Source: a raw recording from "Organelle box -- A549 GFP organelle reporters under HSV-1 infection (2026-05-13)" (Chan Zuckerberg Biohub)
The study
Live A549 human lung adenocarcinoma cells, each well carrying one GFP-tagged organelle marker, were left uninfected or given mCherry-tagged herpes simplex virus 1 (HSV-1) at MOI 3 and imaged on a spinning-disk confocal every 3 h.

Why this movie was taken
It is one of 16 fields from infected well C4, with nine uninfected fields from well D4 for comparison; fields of one well may overlap and are not independent replicates. It was not chosen for what it shows. Top left: GFP-EEA1, marking early endosomes, as a maximum projection that may not span the cells' whole depth. Top right: label-free phase. Bottom left: the virus's mCherry, which fills infected cells. Bottom right: Hoechst (DNA). The last three are single planes. There are 8 frames, 0 to 21 h after virus was added; 0.352 µm per pixel. Cells can move, divide or detach unseen between frames. Contrast is fixed; fluorescence is shown with gamma 0.7, and the brightest parts can saturate. Bleaching, drift and focus are uncorrected.

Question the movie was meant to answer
Do the EEA1 signal, cell shape, nuclei and viral mCherry change over 21 h after virus is added, and if so when and in which cells?

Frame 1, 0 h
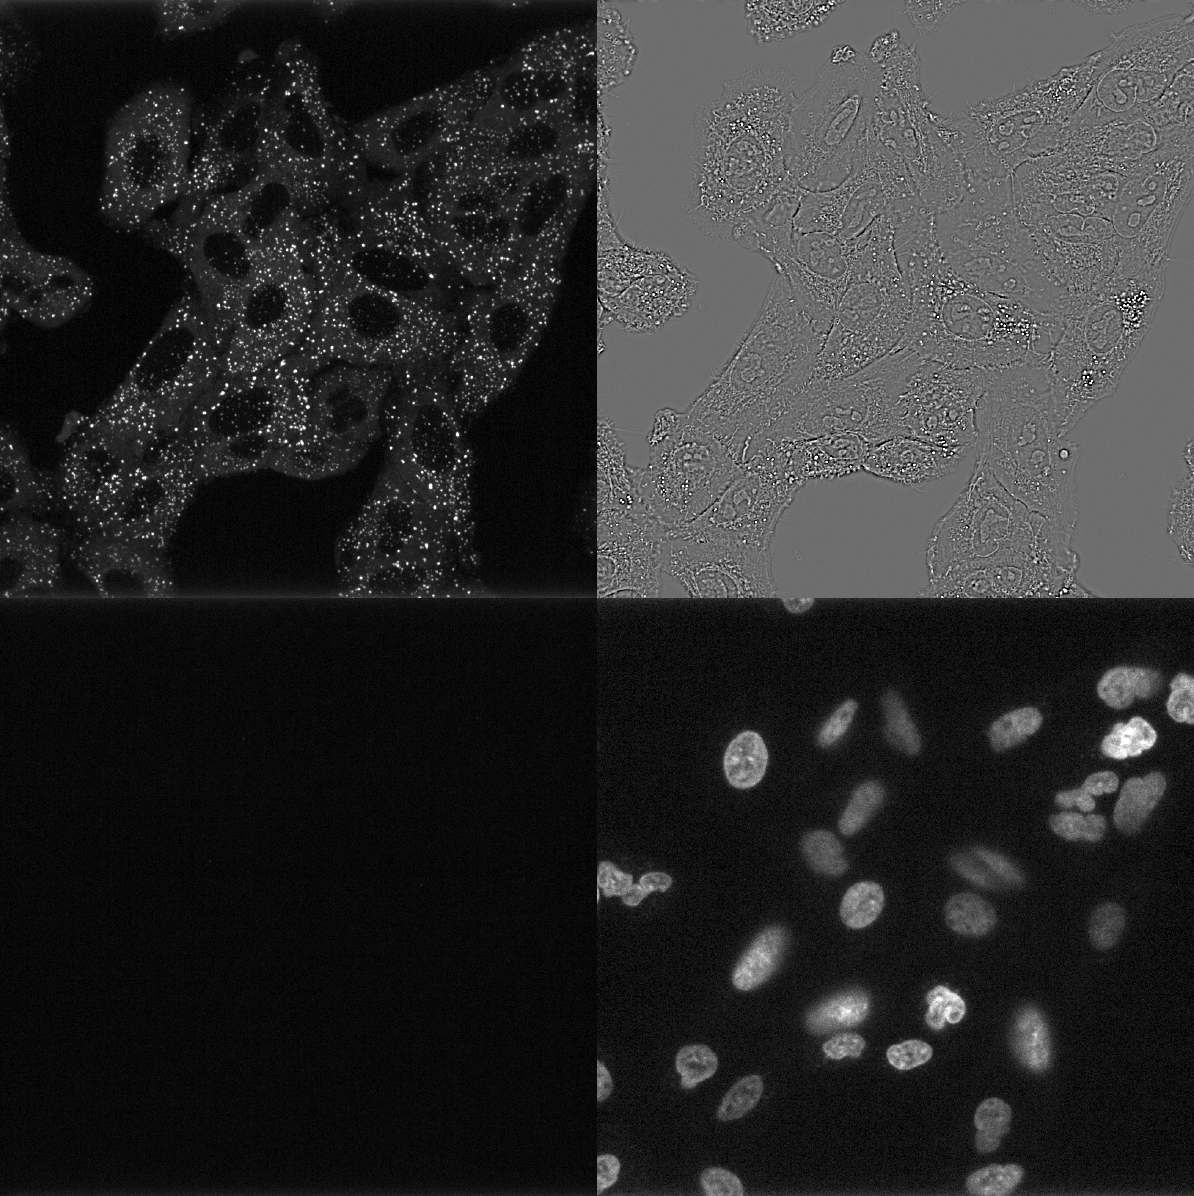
These A549 lung epithelial cells are in their baseline state, spread flat in a cohesive island with open ground around it. EEA1 is a tether that binds Rab5-GTP and the lipid PI3P on early endosomes and helps incoming vesicles fuse, before cargo is recycled or sent toward lysosomes. GFP-EEA1 accordingly marks many separate puncta throughout the cytoplasm, over a weaker diffuse pool that is probably unbound protein, and is largely excluded from the nuclei. Cells already differ: one near the island's lower edge has few bright puncta and mostly diffuse signal, so such a pattern later would not by itself indicate infection.

In other work, HSV-1 enters by fusing at the plasma membrane or from endocytic vesicles, depending on cell type. Its capsid then delivers DNA to the nucleus, where viral genes are expressed and genomes replicate. The mCherry reporter should therefore appear only after hours of viral expression, and its panel is empty here, which does not exclude virus already bound or entering.

Most nuclei are smooth ovals with textured chromatin, and phase shows nucleoli. Several are lobed or fragmented-looking, and a few cells hold clusters of refractile granules or vacuoles; these irregularities precede any visible viral expression. The experiment asks whether endosomes, shape and nuclei change as mCherry rises.

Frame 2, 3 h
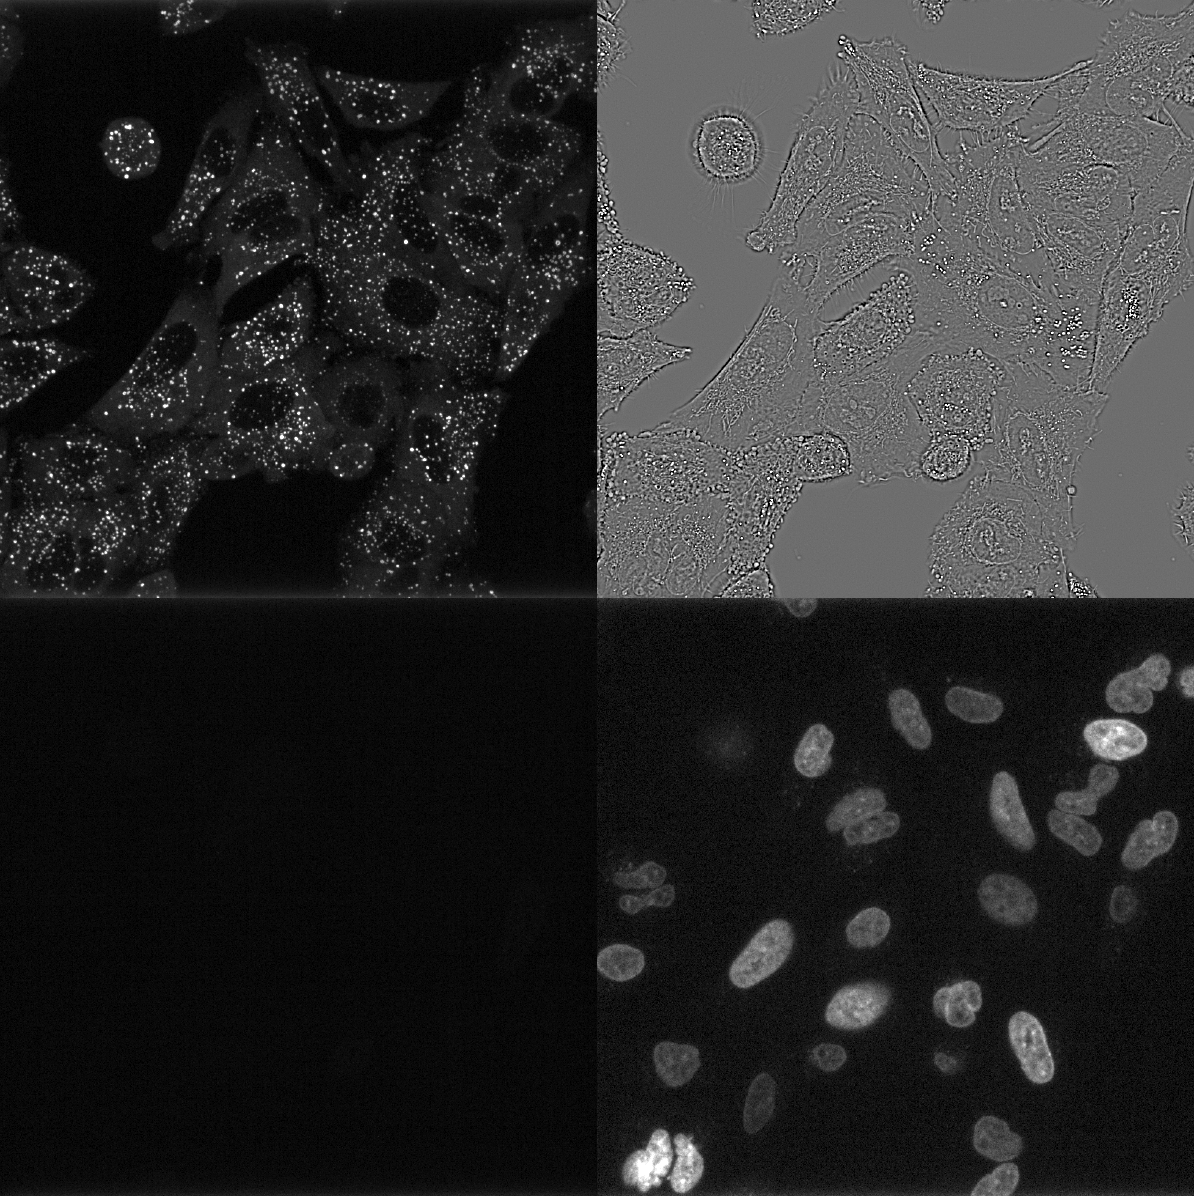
The island is rearranging while viral reporter expression is only just starting. Four cells carry a trace of mCherry barely above background: the narrow cell at the island's right edge, an upper central cell, a sphere above the island and one of two small rounded cells on the lower edge. In other work, HSV-1 immediate-early genes are active by about this time, so infection is probably under way in more cells than the reporter shows.

Cells have shifted and narrowed, opening gaps inside the island, whereas uninfected fields stay cohesive or spread further over the same hours. The spread cell at its upper left has been replaced by that sphere, with radiating retraction fibres, most likely the same cell pulling in its edges. Mitotic rounding, early infection or loss of adhesion could each explain this; its DNA lies largely outside the single Hoechst plane, so chromosome condensation cannot be checked. Both small rounded cells show small, dim nuclear sections.

Spread cells keep dispersed EEA1 puncta, so early endosomes have not collapsed generally. The sphere's few large, bright spots may be clustered endosomes, or puncta overlapping in projection. The punctum-poor cell persists, and its fragmented-looking nucleus stays lobed, supporting pre-existing variation.

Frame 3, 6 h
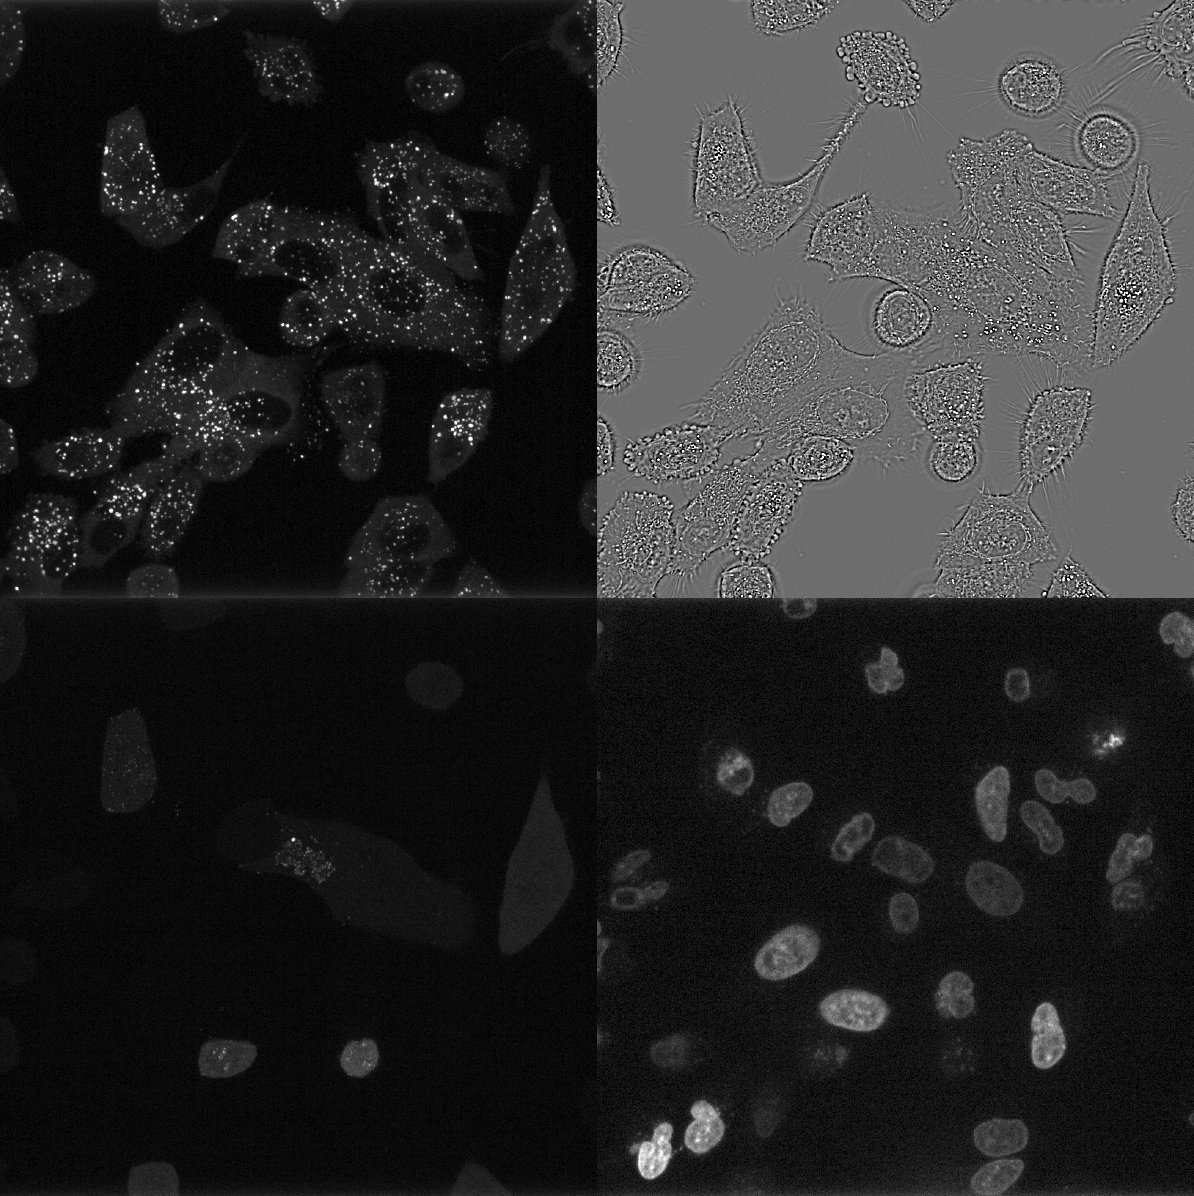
Viral reporter expression is now obvious in a subset of cells, over roughly a third of the cell-covered area. Diffuse mCherry fills the spindle-shaped cell at the island's right side, a polygonal cell at upper left, a rounded cell near the top and, faintly, large central cells. It also fills both small cells that had rounded on the lower edge by 3 h, so rounding came at or before the first trace of reporter there. A cluster of mCherry granules already lies over one central nucleus while that cell's diffuse signal is weak, so tagged protein, aggregated or in a viral structure, is concentrating there early.

Several reporter-positive cells, including the upper round one, now have hollow or rimmed Hoechst patterns. Elsewhere, HSV-1 replication compartments push host chromatin outward (PMC6832731); that probably explains these, though a single plane limits certainty.

The island has fragmented as many cells retract, cutting cell cover from about three quarters of the field to 60%. One blebbing, tethered cell lacks clear mCherry, so shape change and reporter are not tightly coupled. A sphere at upper right, also without clear mCherry, holds condensed chromatin, from mitosis or death. The 3 h sphere may have respread as the polygonal cell, arguing against irreversible detachment. EEA1 puncta persist in reporter-positive cells, so early endosomes have not generally dispersed.

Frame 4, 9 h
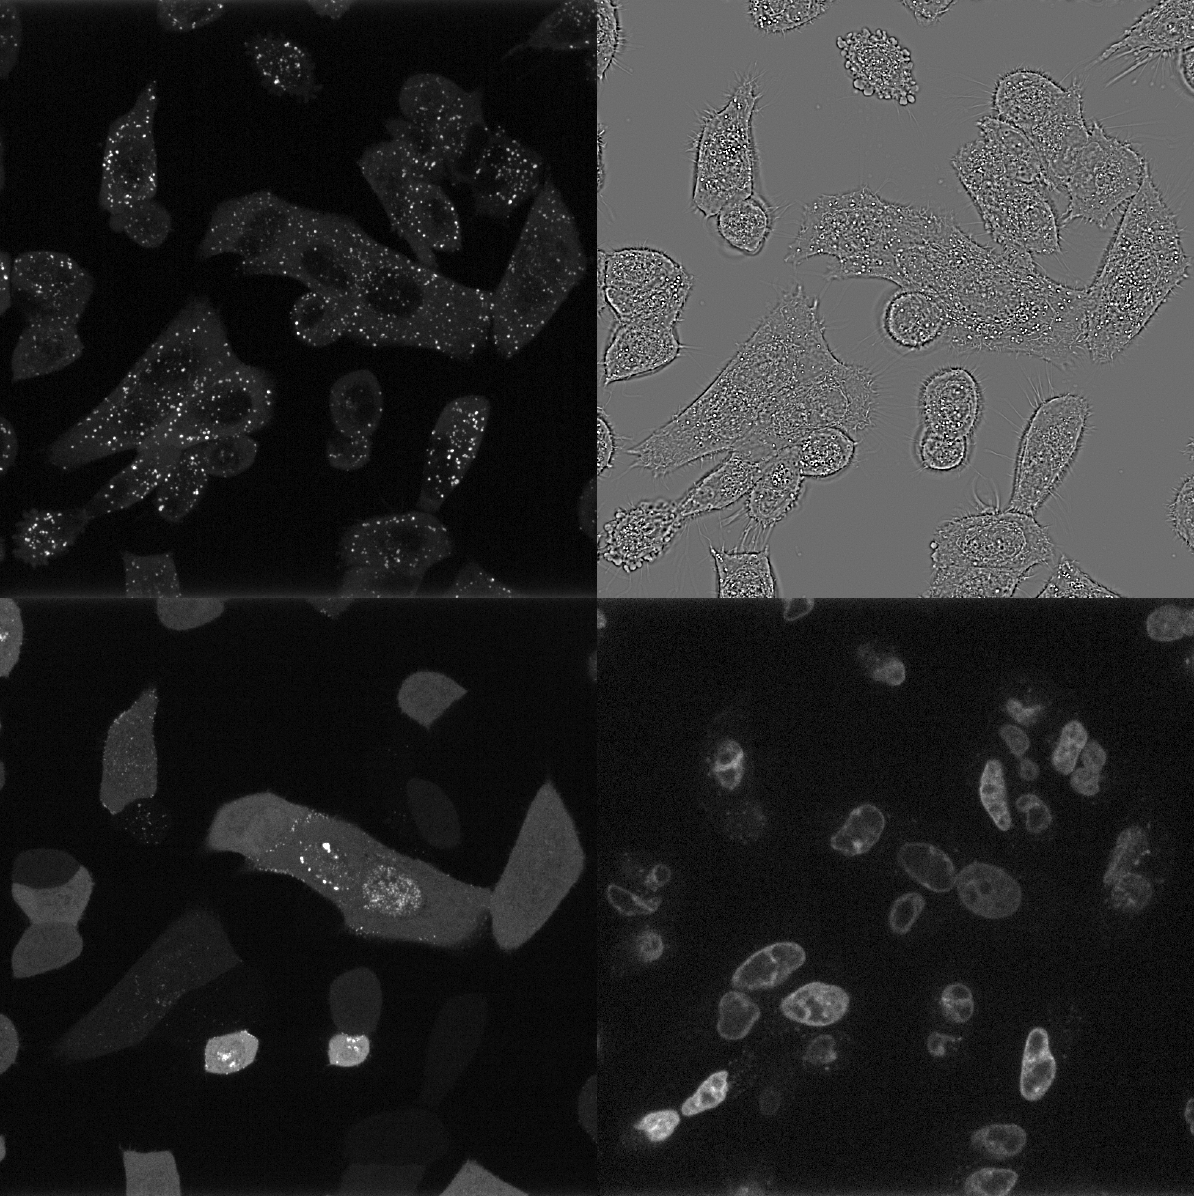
Infection has moved into high-level viral expression, with unequal timing between cells: reporter now covers about three quarters of the cell area, against a third at 6 h. mCherry has brightened in cells positive at 6 h and appeared in more, including the large spread cell at lower left.

The central nucleus that carried many granules now has a few dominant, much brighter foci, while its neighbour in the central cell mass has gained a fine granular pattern; puncta also line several reporter-positive cell margins. The small rounded cell beside the polygonal one holds about a dozen bright puncta in almost unlabelled cytoplasm, as incoming particles or early foci would look. If the tag is on a capsid protein, the nuclear structures could be assembly sites and the marginal puncta virions, but its identity is not given.

Chromatin is rimmed with dark interior compartments in more nuclei, even where mCherry is faint, probably reflecting growing replication compartments. EEA1 puncta lose about half their brightness in the right-hand spindle cell, now broader, and dim in the central cells, but persist in the upper-left polygonal cell. Reduced membrane recruitment or flattening could contribute; uninfected fields keep their puncta over these hours, so general bleaching is unlikely. Two blebbing cells still lack clear mCherry.

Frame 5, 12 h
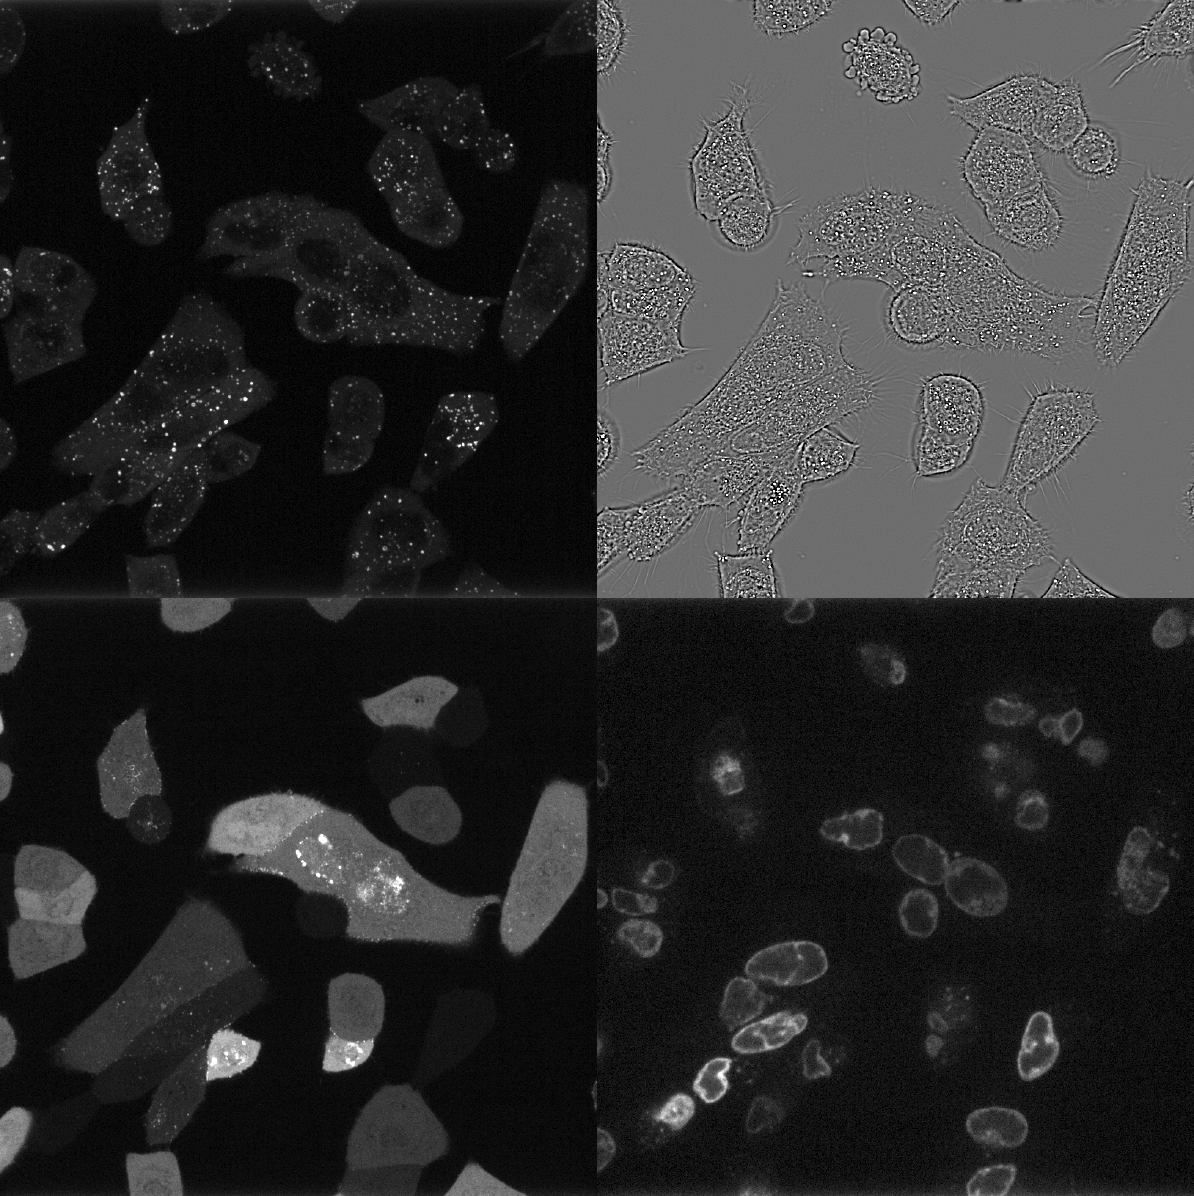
Viral expression has spread to nearly the whole population, about nine tenths of the cell area and, in the most advanced cells, is entering a later stage. mCherry brightens in most positive cells and rises from a trace in the second spread cell at lower left. The finely granular central nucleus has clumped into larger, brighter masses, partly repeating its neighbour's earlier change, which suggests ordered maturation of a viral structure, possibly assembly sites. Both nuclei lie in evenly labelled cytoplasm, so they may share one cell. Puncta now line its border with the dimmer-dotted, brighter neighbour; that sharp border argues against cytoplasmic mixing between those two.

In the lower-left cells, chromatin has moved further to the nuclear rim, leaving dark interiors despite modest mCherry, consistent with expanding replication compartments.

EEA1 puncta dim in the central cells but stay large and bright in low-mCherry cells at lower left. The mCherry-negative blebbing cell at the top also dims, so focus or cell geometry could contribute; uninfected fields show no matching loss, so general bleaching is an unlikely cause. The other blebbing cell has apparently respread, suggesting blebbing can be reversible, while an upper-right cell rounds with little reporter.

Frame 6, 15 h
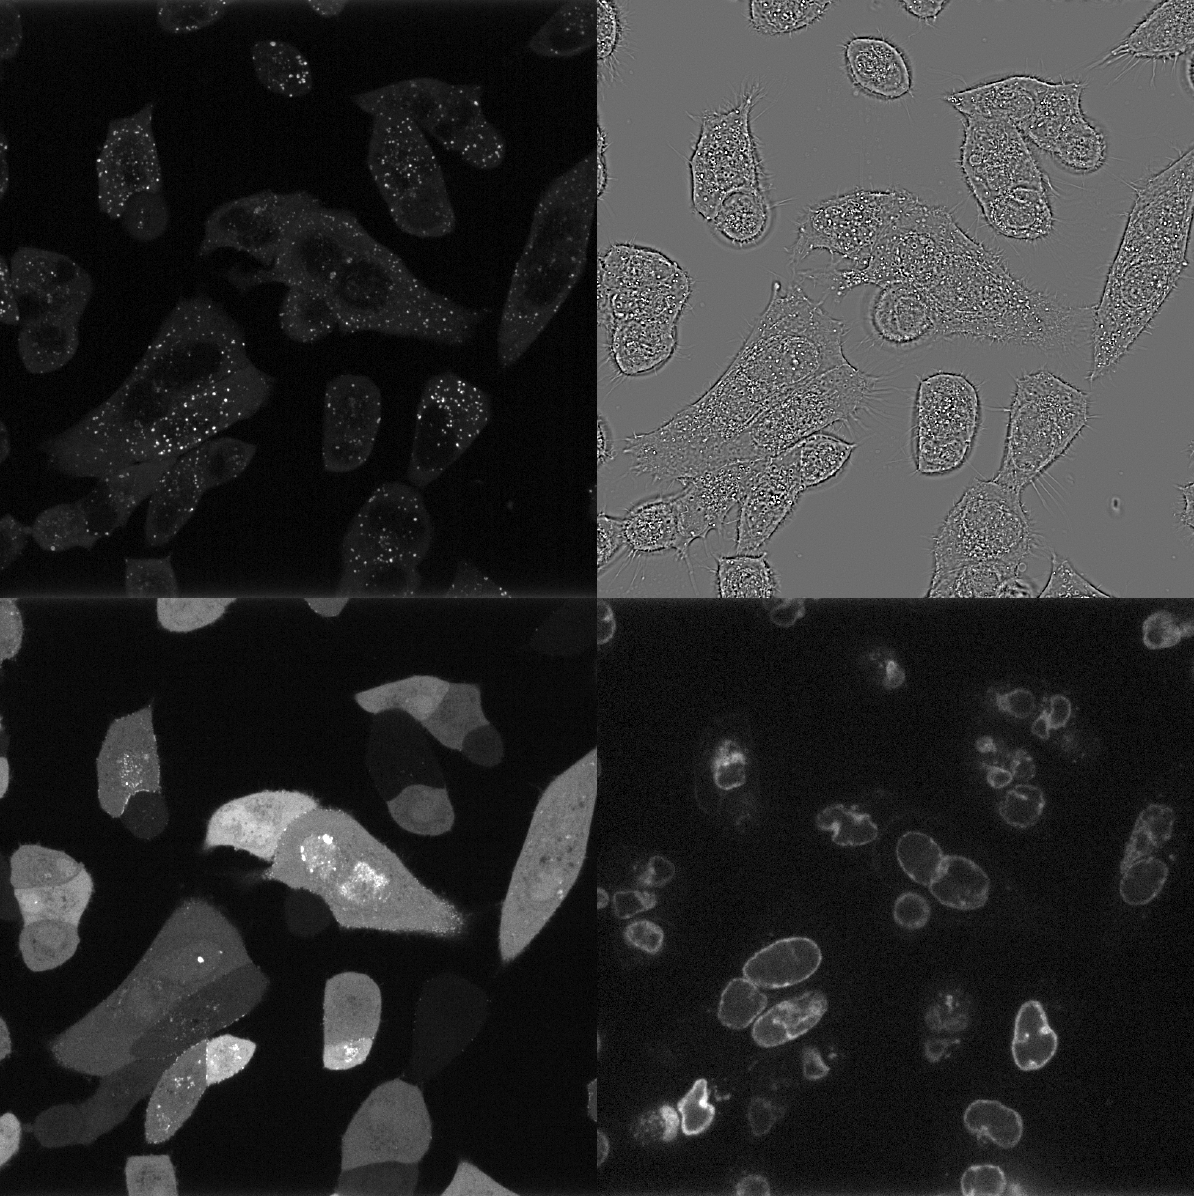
Infected cells keep advancing on separate clocks, and the nuclear mCherry structures are growing brighter in more of them. In the upper-left polygonal cell, the granular cluster over the nucleus is denser and brighter, and puncta line its border with the rounded neighbour. In the larger lower-left spread cell, diffuse mCherry now outlines the nuclei and one bright focus lies inside. In the central pair, the later nucleus's foci merge into one irregular mass, while its neighbour keeps several separate foci. This recurrence in cells at different stages strengthens the case for a viral nuclear structure, possibly assembly sites. Next to the bright upper-right cell, a dim neighbour has brightened about sevenfold, through late-starting expression or secondary infection.

The central cell has pulled in its right-hand tail, leaving puncta concentrated at its tip. The top cell has lost its blebs and its EEA1 puncta are bright again, still without clear mCherry; its 12 h dimming was therefore probably focus or geometry, not bleaching.

EEA1 puncta remain small in the central cells and large in several low-mCherry cells, but also in a moderately positive cell below, so reporter level alone does not predict endosome appearance.

